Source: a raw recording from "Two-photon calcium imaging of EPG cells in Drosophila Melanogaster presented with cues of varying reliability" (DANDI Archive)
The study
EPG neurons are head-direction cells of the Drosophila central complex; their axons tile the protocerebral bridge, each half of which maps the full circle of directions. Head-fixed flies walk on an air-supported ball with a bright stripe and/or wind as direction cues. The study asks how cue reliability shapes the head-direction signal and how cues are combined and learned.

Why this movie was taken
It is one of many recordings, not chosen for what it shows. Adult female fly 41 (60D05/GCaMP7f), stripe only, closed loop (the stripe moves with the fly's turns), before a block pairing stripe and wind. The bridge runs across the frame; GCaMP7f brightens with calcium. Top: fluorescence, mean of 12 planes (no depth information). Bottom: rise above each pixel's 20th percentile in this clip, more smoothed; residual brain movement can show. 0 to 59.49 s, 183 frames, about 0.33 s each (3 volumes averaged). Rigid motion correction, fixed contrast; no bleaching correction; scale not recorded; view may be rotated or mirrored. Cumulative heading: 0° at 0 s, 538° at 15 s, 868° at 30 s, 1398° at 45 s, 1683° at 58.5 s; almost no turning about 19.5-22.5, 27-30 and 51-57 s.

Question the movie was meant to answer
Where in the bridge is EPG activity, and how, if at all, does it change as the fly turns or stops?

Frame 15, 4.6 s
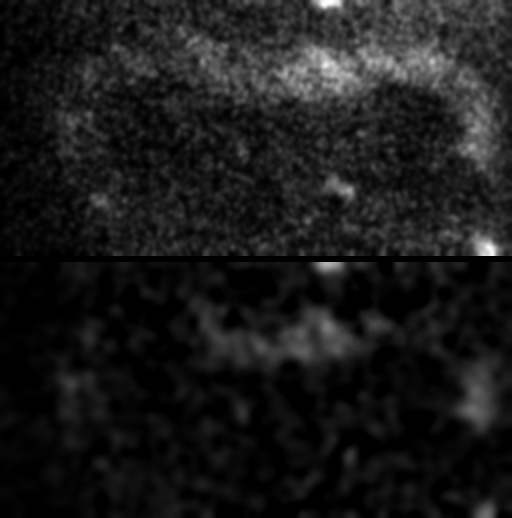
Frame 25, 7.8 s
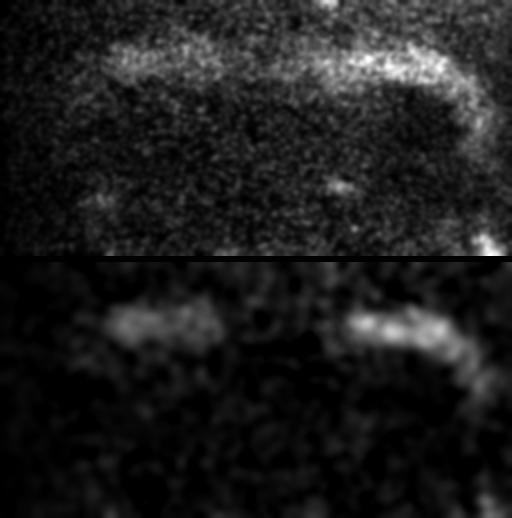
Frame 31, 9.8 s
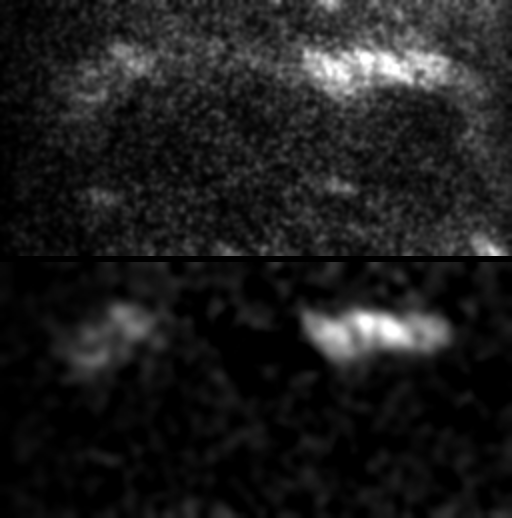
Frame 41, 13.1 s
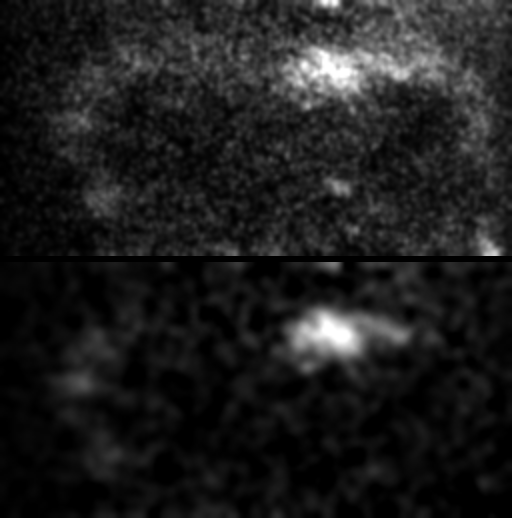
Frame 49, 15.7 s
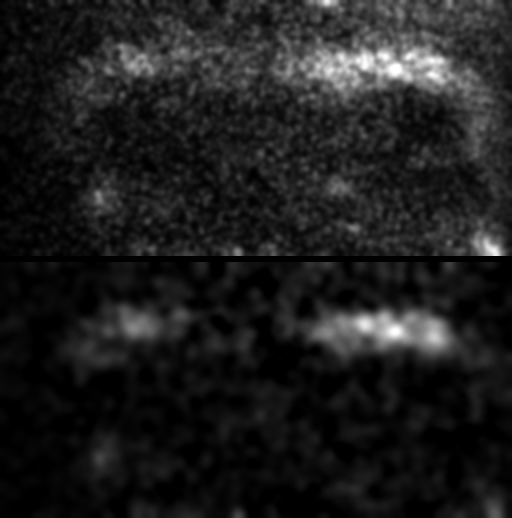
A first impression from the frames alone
Bump sticks then snaps at the same part of the map, which could be a sticky network site or a heading where the stripe is a poor cue. Seen: the bump lingers beside or across the midline at about 4.6-7.2, 13.1-15.0 and 38.2-40.5 s, then reappears in the middle glomeruli within about a second. The notes put the lag at 80° or more each time, at 40-90° per second and similar headings, while slower passes near 25-27 and 47-51 s track. Inference: two causes are confounded because the offset is nearly fixed. The stripe may be unseen or weak there, so integration has low gain, or the EPG ring may have a local pinning site. The snap speeds exceed the reported mean turning speed, which points to correction rather than smooth integration.

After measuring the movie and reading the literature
Fly compass slips on two laps, returns backwards
On two of about five laps by one steadily turning fly, the brain's compass signal fell about 100 degrees or more behind and then corrected within about a second or two, once by clearly sweeping backwards against the turn; why is not known.

Tests the claim needs that could not be run: absolute stripe position, other offsets, darkness and full-rate heading. A test that could be run, whether slips depend on map sector at matched speed, was not significant (p = 0.14, 25 fast intervals). So the cause cannot be decided here.

What is seen: one bump repeated in each half of the bridge, with the halves agreeing to about 12 degrees. On 2 of 5 passes the bump falls far behind heading at recorded samples, 97 degrees at 15.0 s and 130 at 40.5 s. Both survive correction for static unevenness of the map (107 and 129). The first reported pass is insecure, because its lag lies between heading samples.

The three returns differ. The first goes forward, the second collapses and reappears in a frame or two, and the third travels backwards for about 1.6 s through intermediate glomeruli while recorded heading advances. Averaging three volumes per frame could hide only a forward sweep near 1000 degrees per second. Averaging 12 planes and normalising dim glomeruli could distort phase at the midline, and they do matter: on tracked epochs the decoded phase already slows before heading 180 and runs about three times too fast just after it. Part of the common 'sticks then snaps' look is therefore static. The clip was chosen as the one with most turning of three, which favours finding slips.

'Sticky' is a poor description: with the fly still, the bump wandered 67 degrees in one place and held to 3 degrees in another. Weak anchoring with later recapture by the stripe is my preferred, inferred reading. Against it, an equally weak bump tracked a slow pass, starting strength barely predicts slip, and two crossings showed no strengthening.

None of five other movies shows the pattern, but only one turned as much as two laps, more slowly, and it tracked well. Nothing here extends beyond one movie of one fly.

The passages of the source paper I read treat block-wise offset and imposed cue shifts. Flow or jump after imposed displacement, drift without cues and cue resets are known. What is left as new is one spontaneous backward return, worth checking in this fly's whole recordings with full-rate heading and stripe position.

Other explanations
1. Uneven network or map (about 20%). For: static slope of 0.3-0.5 then 3 across headings 100-200 even on tracked epochs; weak midline bump in both movies of this fly. Against: wandering while still speaks against pinning; 2 of 5 passes slip, not all; fly 39 does not show it.
2. Decoder or glomerular normalisation at the map closure (about 15%), raised after a check. It can produce the apparent dwell and much of the common snap place. It cannot produce the -107 and -129 lags that survive calibration, nor the backward sweep visible in frames.
3. Turning speed or indicator delay (about 12%). May explain pass 1; fast intervals outside the sector also slip (median 14). Delay alone cannot reverse the bump, and lag models fail.
4. Heading record (about 8%). Only 1.5 s samples, and the paper smooths heading. Pass 2 lag grows over three samples; an unrecorded turn reversal around 39-42 s is not excluded.

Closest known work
Nearest opened: PMC9286743 (passages), a fly ring-attractor model in which large displacements (about 90 deg and up) jump and smaller ones flow, said there to match Seelig & Jayaraman 2015 and Kim et al. 2017. Same: quick relocation by flow or hop. Differs: imposed stimulation. Left as new: one spontaneous slip with backward travel during a closed-loop turn.
PMC5440168 (opened, passages): bump tracks turns, drifts in darkness, cue jumps can reset it; no slips of this kind in the passages read.
PMC12724720 (opened, passages): about 200 ms bump lag, drift in darkness, anchoring by a cue; lag much shorter.
PMC12321575 (opened, passages): poorer cue gives wider, lower bump and poorer accuracy, compared between blocks and flies.
PMC10060160: abstract only (search result); mouse drift and reorientation. PMC4704792, PMC7753972: not in the open collection, unread.

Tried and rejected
My first claim of a nearly fixed landing site ahead of heading: dropped; landings spread over 60 deg, lead ranges -25 to +45, and static calibration cuts the 31.5 s lead from 53 to 15. My first claim that all five crossings strengthen the bump: wrong, 3 of 5. Pinning. Pure delay. Cross-fade for frames 126-127. Motion, saturation, duplicates. Using 15981992 to separate map phase from stripe azimuth: impossible, heading is relative to clip start.

